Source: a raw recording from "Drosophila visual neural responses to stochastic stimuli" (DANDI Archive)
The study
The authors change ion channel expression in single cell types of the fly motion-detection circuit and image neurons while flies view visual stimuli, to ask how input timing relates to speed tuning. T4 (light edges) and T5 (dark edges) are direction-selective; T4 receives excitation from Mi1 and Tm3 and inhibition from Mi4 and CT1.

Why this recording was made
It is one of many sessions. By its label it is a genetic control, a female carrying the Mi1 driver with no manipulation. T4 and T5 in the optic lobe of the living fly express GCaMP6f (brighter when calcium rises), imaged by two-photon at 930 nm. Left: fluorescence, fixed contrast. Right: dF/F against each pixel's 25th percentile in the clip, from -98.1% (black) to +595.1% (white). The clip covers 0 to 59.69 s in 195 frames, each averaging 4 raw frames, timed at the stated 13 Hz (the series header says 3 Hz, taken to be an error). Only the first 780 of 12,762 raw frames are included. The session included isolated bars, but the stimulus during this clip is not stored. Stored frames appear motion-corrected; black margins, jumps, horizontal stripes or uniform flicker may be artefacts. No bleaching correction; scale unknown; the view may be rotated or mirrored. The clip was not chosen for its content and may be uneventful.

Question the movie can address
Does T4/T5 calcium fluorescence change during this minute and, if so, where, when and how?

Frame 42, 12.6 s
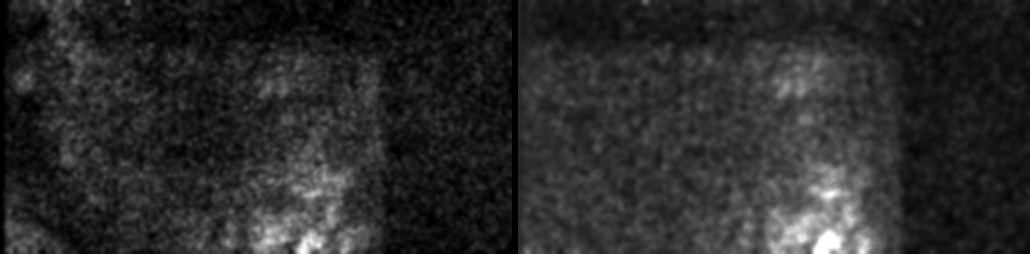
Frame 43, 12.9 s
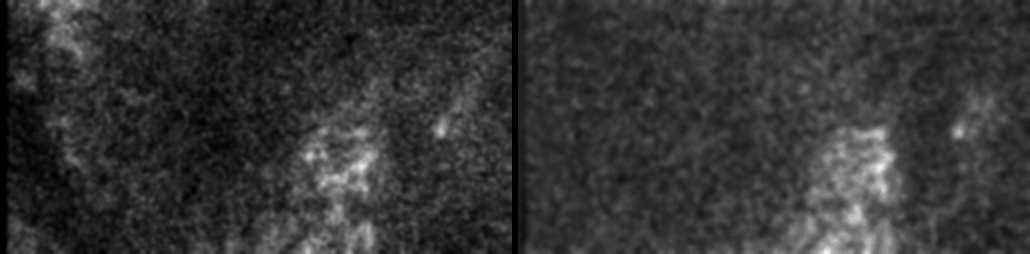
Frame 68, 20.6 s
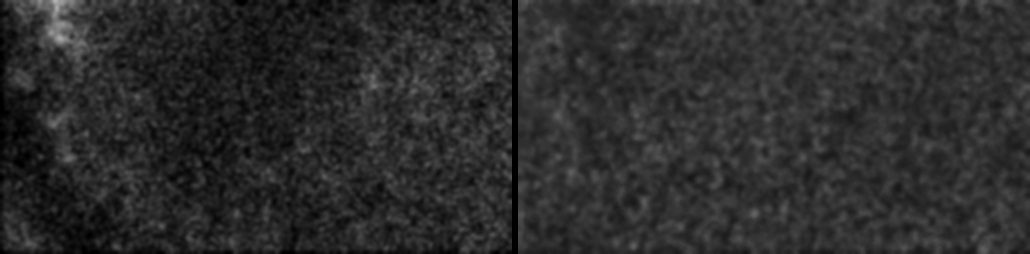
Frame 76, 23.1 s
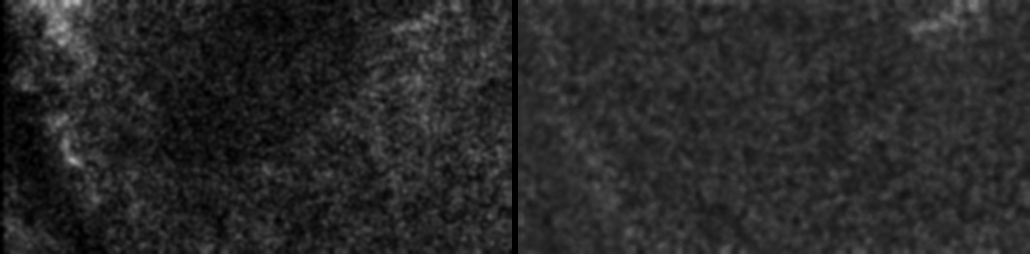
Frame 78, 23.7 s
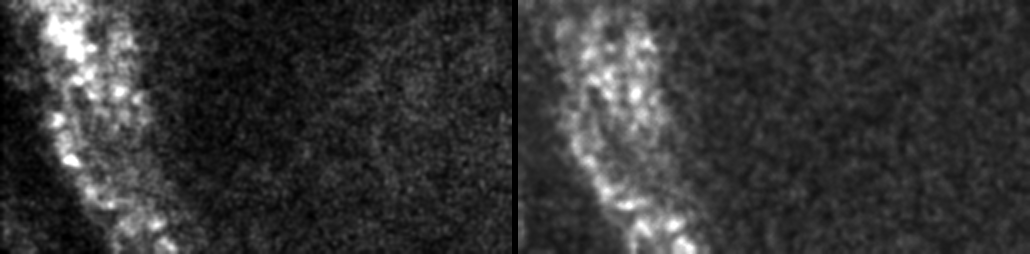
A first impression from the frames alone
The outer arbors fire before the first light-associated front and, in time-mirrored order, after the reverse one. Seen: the outer bands are active from about 8.3 s to about 10.5 s, before the strip-to-broad-region front (11.1 to 13.3 s). A compact group in the same territory is active from 36.9 to 38.8 s, after the broad-region-to-strip front (33.8 to 36.0 s). Arithmetic on the note times: the matching ends of the two fronts sum to about 47.1 s (11.1+36.0 and 13.3+33.8). Mirroring the bands about that sum predicts roughly 36.6 to 38.8 s, nearly the window of the compact group. Inference: these arbors look at visual space beyond the strip's end of the path, although they lie on the opposite side of the tissue. That suggests two retinotopic sheets in one plane, perhaps with a fold or opposite map order (for example lobula plate beside medulla layer 10 or lobula layer 1), rather than the one continuous map the notes assume. Because both directions drive this territory, it may hold mixed direction subtypes. Main doubt: the overlap of the bands with the compact group is judged by eye, and only one complete pair of sweeps is available.

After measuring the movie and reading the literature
Early bands repeat; the mirrored return mostly fails
In one fly, thin bands of motion-detecting nerve endings lit up about three seconds before the main wave of activity and did so again in the next cycle, but only a small patch near them lit up at the mirrored time when the wave ran the other way, so a second, reversed visual map is not shown.

The mirrored return does not hold for the outer bands as a whole, and the idea of a second, reversed visual map is not supported.

The activity and stray light suggest four edge sweeps about 12 s apart (light, dark, light reversed, dark reversed) and the start of a fifth; the stimulus is not stored. In each sweep a front runs along a U-shaped path. The two light fronts mirror each other closely: their times sum to 47.14 s per pixel, so the first reader's arithmetic is right.

The early bands are real. Two thin parallel bands light up at 8.3 s, nearly 3 s before the strip, and again at 57 s, in 2 of 2 forward light sweeps. The two episodes share 478 pixels, against 44 expected.

The late half is much weaker. A compact patch fires at 36.9-38.8 s, in the predicted window. It shares pixels with the second band episode (580 of 749) but few with the first (160). Seen from the bands, only 233 of 1,248 twice-active pixels fire late (19%, against 10% for the region), and in coarse tiles the overlap is at chance: 1 tile of 80. Only one reverse light sweep exists.

Opposite map order predicts that pixels firing earliest in the bands are reached last by the front. That holds for the second episode (rho -0.74) but reverses sign for the first (+0.33). None of five other flies establishes it, and one has the opposite order (+0.65). My first version of this test let the main front into the window; I have withdrawn it. In the two other flies with more late activity in early pixels (2 of 4 testable), the timing is not mirrored.

Could processing have produced this? Averaging four raw frames limits timing to 0.31 s, so order within the 2 s episodes is coarse. Each pixel blends several arbors, and one optical section can overlay layers, so 'the same pixel' need not be the same cell. The excerpt gives one complete cycle, and its end cuts off the fifth sweep. Displaced, black-edged frames affect front times near 34 s, but not the bands or the patch.

The likeliest reading is that several T4/T5 layers share this area and something tied to the stimulus, such as an edge entering the display or reflected light, drives some of them at a second time. This is inference. The nearest paper opened, on the second optic chiasm, already makes adjacent, differently oriented maps expected. The source paper could not be opened. What remains is an unexplained early band response that repeats.

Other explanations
1. Two retinotopic sheets or a fold, with different or opposite map order (the first reader's idea): about 20% for a second map of any order, about 5% for opposite order. For: position jump; mirror sum of the patch 46.6-47.0 s; reversed order with the second episode (-0.74). Against: bands and late tiles overlap at chance (1 of 80), order test has the opposite sign with the first episode (+0.33), and 0 of 5 other flies establish reversal.
2. Bands and compact patch are different cells with unrelated responses that meet in the window: about 25%. For: 81% of band pixels do not take part; 160/749 patch pixels in the first episode. Against: 580/749 in the second.
3. State-dependent or spontaneous activity: about 2% for the bands (they recur in phase), higher for the patch, which was seen once; about 7% overall.
4. Motion or registration artefact: about 3%. Bands and patch lie outside frames 80, 110-114 and 152-155, which have black margins; front times at 33.5-34.8 s are affected.
5. Mixed direction subtypes in the territory: compatible with all of these; not tested, because pixels here mix several cells.

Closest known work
All opened in passages only, not read in full.
Nearest: PMC6797552, anatomy of the second optic chiasm: medulla to lobula crosses with inversion of the anteroposterior axis; medulla-lobula plate and lobula-lobula plate fibres, including T4 and T5, do not cross. Same: differently oriented maps near each other are expected. Differs: no activity recorded. Left as new: only an unexplained, phase-locked early episode in bands.
PMC7069908, review: four subtypes end in four lobula plate layers by direction. Same: parallel direction-dependent bands expected. Differs: no early episode or mirrored timing in the passages.
PMC5047565: T4/T5 terminal layers imaged with gratings; partly shared regions. Differs: no travelling-edge timing.
PMC13211874: ON and OFF edges in four directions used to find T4/T5 terminals. Same type of stimulus as inferred here; no double episode in the passages.
PMC12488493: eye-to-medulla map; each eye sees less than 10 degrees into the opposite hemisphere. Bears on whether an early edge is directly visible.

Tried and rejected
Needed and not possible: receptive field per pixel from the stimulus log, anatomical z-stack, later cycles (only 780 of 12,762 raw frames), single-cell separation.
Rejected: the earlier order test, contaminated by the main front (at the 59.7 s cut-off 1,268 of 4,648 active pixels lay at x<140), rerun cleanly in a check. Time-versus-x slope in the bands: flat (r 0.00, -0.08). Dark edges: early 22.5 s plus late 49.2 s in the compact mask suggests a sum near 71.7 s against 71.9 s for dark fronts, but 0 pixels pass threshold in both, so it does not support the claim. Light-front mirror, the positive control, works in main and in 3 of 5 others but fails in rec_15983432 (+0.12) and rec_15982194 (+0.38), so failures there carry little weight.

